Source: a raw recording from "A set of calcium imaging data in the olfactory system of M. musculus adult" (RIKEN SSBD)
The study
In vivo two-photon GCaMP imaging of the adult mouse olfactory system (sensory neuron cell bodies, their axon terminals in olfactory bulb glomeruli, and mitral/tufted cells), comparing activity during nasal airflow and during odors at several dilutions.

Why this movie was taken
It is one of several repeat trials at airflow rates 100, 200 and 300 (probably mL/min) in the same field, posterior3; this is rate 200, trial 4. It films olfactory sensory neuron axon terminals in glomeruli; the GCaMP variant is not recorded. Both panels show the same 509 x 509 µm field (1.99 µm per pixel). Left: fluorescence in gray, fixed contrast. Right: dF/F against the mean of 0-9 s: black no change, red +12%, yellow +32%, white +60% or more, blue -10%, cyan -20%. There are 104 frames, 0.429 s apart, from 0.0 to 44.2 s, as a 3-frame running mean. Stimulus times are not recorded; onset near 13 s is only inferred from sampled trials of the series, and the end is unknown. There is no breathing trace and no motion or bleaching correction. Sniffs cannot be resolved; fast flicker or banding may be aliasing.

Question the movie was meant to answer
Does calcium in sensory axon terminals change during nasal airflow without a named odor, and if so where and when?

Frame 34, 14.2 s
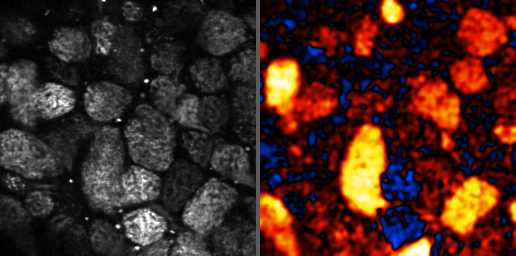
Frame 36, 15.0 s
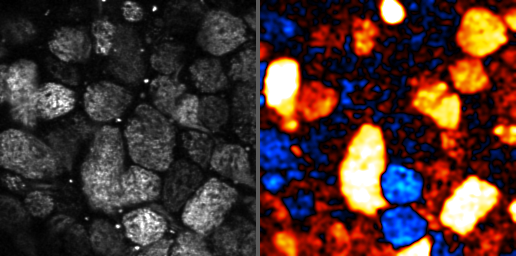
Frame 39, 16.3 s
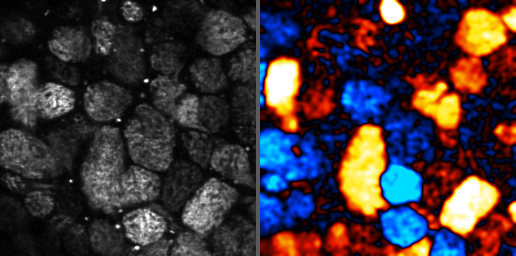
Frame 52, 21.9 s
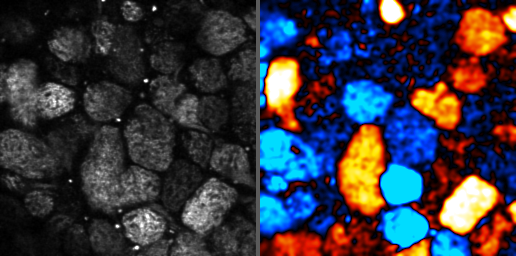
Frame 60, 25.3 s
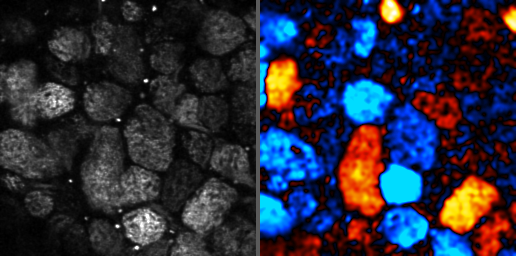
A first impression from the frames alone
Suppression builds and recovers more slowly than excitation, which indicator kinetics would not predict. Seen: many excited glomeruli lose much of their signal within one to two seconds of 23.6 s. The deepest dip is still beyond the display limit at 26.2 s, about 17% low at 27.9 s, 10 to 12% low at 30.9 s and about 5% low at 33.5 s. Suppression also deepens through the airflow while most excitation fades. Known: GCaMP usually follows calcium increases faster than decreases, and recovery from suppression is an increase. Inference: the slow recovery is probably biological, such as slowly returning tonic firing, lasting adaptation or outlasting GABA-B or dopamine action. Suppression does not simply mirror the current excitation of its neighbours.

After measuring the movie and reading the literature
Air-suppressed glomeruli recover slower than excited ones
In one patch of mouse olfactory bulb, clusters of smell-nerve endings that dimmed during air flow usually took longer to come half-way back after the flow stopped than excited clusters took to lose half of their drop, but the cause was not tested.

The cause of this effect could not be tested: there is one field, no drug, no cell-body recording, no filtered-air control, and the raw data were unavailable. What follows separates what is seen from what is inferred.

Sensory axons fire at rest, so their glomeruli can dim as well as brighten. Seen: the deepest glomerulus falls to -0.41 by 23 s and returns through -0.22 at 28 s to -0.08 at 33.5 s. To each trace's own late baseline, suppressed glomeruli half-recovered later than the slowest excited glomerulus of the same movie in 44 of 46 glomerulus-trials, over six movies at three flow rates; both exceptions are the lower round glomerulus. Masks drawn from other movies agree in 6 of 6. Dips deepened through the flow in every movie for five of eight suppressed glomeruli, less reliably for the others.

The choice of baseline matters. Measured to absolute zero the count is 22 of 47, because the long excited glomerulus keeps a tail for 9 to 19 s in three movies. So the claim is about the fast part of excitation, not all of it.

Could processing make it? A 3-frame mean treats rises and dips alike in a synthetic test, and changing the assumed display power does not alter the ordering. Lateral drift and shared baseline drift do not account for it. Some puncta fell 4 to 10%, so axial shift is not excluded for weak dips.

The reader's indicator argument needs repair. For steady steps a linear indicator settles equally slowly in both directions. Nonlinearity allows about 1.5-fold asymmetry, too little for the slowest glomeruli, but about enough for two of them. The better evidence is internal: at matched depth the deepest glomerulus recovered later than its lower neighbour in 6 of 6 movies, though barely at rate 300. Against this, dimmer suppressed glomeruli recover more slowly (rho -0.79, n = 8), which leaves indicator level or depth in play.

Suppression is not an instantaneous mirror of neighbouring excitation: the adjacent glomerulus sags while the dip deepens. A delayed copy fits very well, R2 0.95 to 0.99, no worse than a slow step. Delayed lateral inhibition, receptor-level inhibition, trace odour and slow return of tonic firing all stay open. Brief brightening before some dips suggests overlapping fast and slow processes (inferred).

The record holds no text and the likely source could not be opened. The nearest paper opened reports inhibitory odour responses in these terminals. The airflow-only stimulus and the recovery times are what may remain new.

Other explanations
1. Indicator or calcium handling that differs between glomeruli, about 20%. For: baseline-brightness relation, unknown GCaMP, S4 and S2 within or near model limits. Against: S1 is bright (second highest F0 of the eight) yet slower than S2 and S4; single-constant model too small for S1, S3, S6-S8. The reader's premise that a dye rising faster than it falls predicts fast recovery is unsound for steps in steady firing: equal speeds are the linear expectation.

2. Slow wash-out of a trace inhibitory odour, about 25%; this is one version of the peripheral reading and overlaps with the best explanation. For: tails in E1 and E2. Against: most excited glomeruli switch off within 2 s. Untested.

3. Drift, bleaching, focus, about 5%. Baselines do shift between trials, e.g. 200_2 up and 300_4 down. Against: ordering survives drift correction; S1 texture correlation during the dip 0.94-0.98, slope 0.54-0.63. For: in the main movie 4 of 6 bright puncta fall by 4-10% at some point during or after the flow, and one falls 17% at rate 300; axial shift is not excluded for weak dips such as S5.

4. Blood absorption, about 5%: expected to be shared and small, not 40% in one glomerulus (established knowledge). Not measured.

5. Suppression following excitation of neighbours: an instantaneous mirror is not supported, since adjacent E1 sags while S1 deepens in 6 of 6 movies. A DELAYED version is supported as well as any other.

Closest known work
Nearest opened: PMC7335155 (passages), GCaMP3 in sensory terminals of mice; notes inhibitory odour responses, more easily seen in glomeruli than in cell bodies, and GABA-B/D2 as possible routes. Same: suppression in the same compartment. Differs: odours and mixtures, not airflow alone; no recovery kinetics in the passages read. Left as possibly new: suppression by unnamed airflow that builds and recovers more slowly than excitation, and at different speeds in different glomeruli.

PMC13116878 (passages): resting glomerular activity partly driven by airflow; cites Iwata 2017 for airflow responses in about half of glomeruli. No such time courses in passages read.

PMC3578271 (passages): odour-inhibited juxtaglomerular neurons and glomeruli; different cells, dye and stimulus.

PMC5676773 (passages): fly; inhibitory odours reduce constitutive receptor activity, a candidate mechanism only.

PMC7378796 (passages): sniff-locked sensory terminals; no slow suppression in passages read.

PMC6597857 (passages): inhalation-linked suppression in mitral/tufted cells, including clean air.

PMC9352350 (passage): sensory map; no kinetics of suppression found.

Not opened: Iwata 2017, Inagaki 2020 (named in PMC7335155), and PMC7443284 (tried, not open).

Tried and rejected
Rejected as sole cause: lateral drift, shared baseline drift, hand-chosen regions (held-out masks), display power, 3-frame averaging (synthetic test), dip size (matched depth, a check, though the difference nearly vanishes at rate 300), one-constant Hill nonlinearity for the slowest glomeruli.

Not rejected: per-glomerulus indicator differences (rho -0.79 with brightness), delayed lateral inhibition, trace odour, axial motion for weak dips.

Dropped: the earlier idea that excitation as a whole ends within one to two seconds (E1 and E2 keep a tail); exponential constants as the main measure (bounds reached). The ROI-level Mann-Whitney test (p = 0.0002 to late baseline, 0.001 to zero) treats glomeruli of one field as independent and is not relied on.

The movie is an averaged, smoothed 8-bit excerpt; unsmoothed raw data were unavailable. Regions are hand-placed discs. Searches were exhausted.

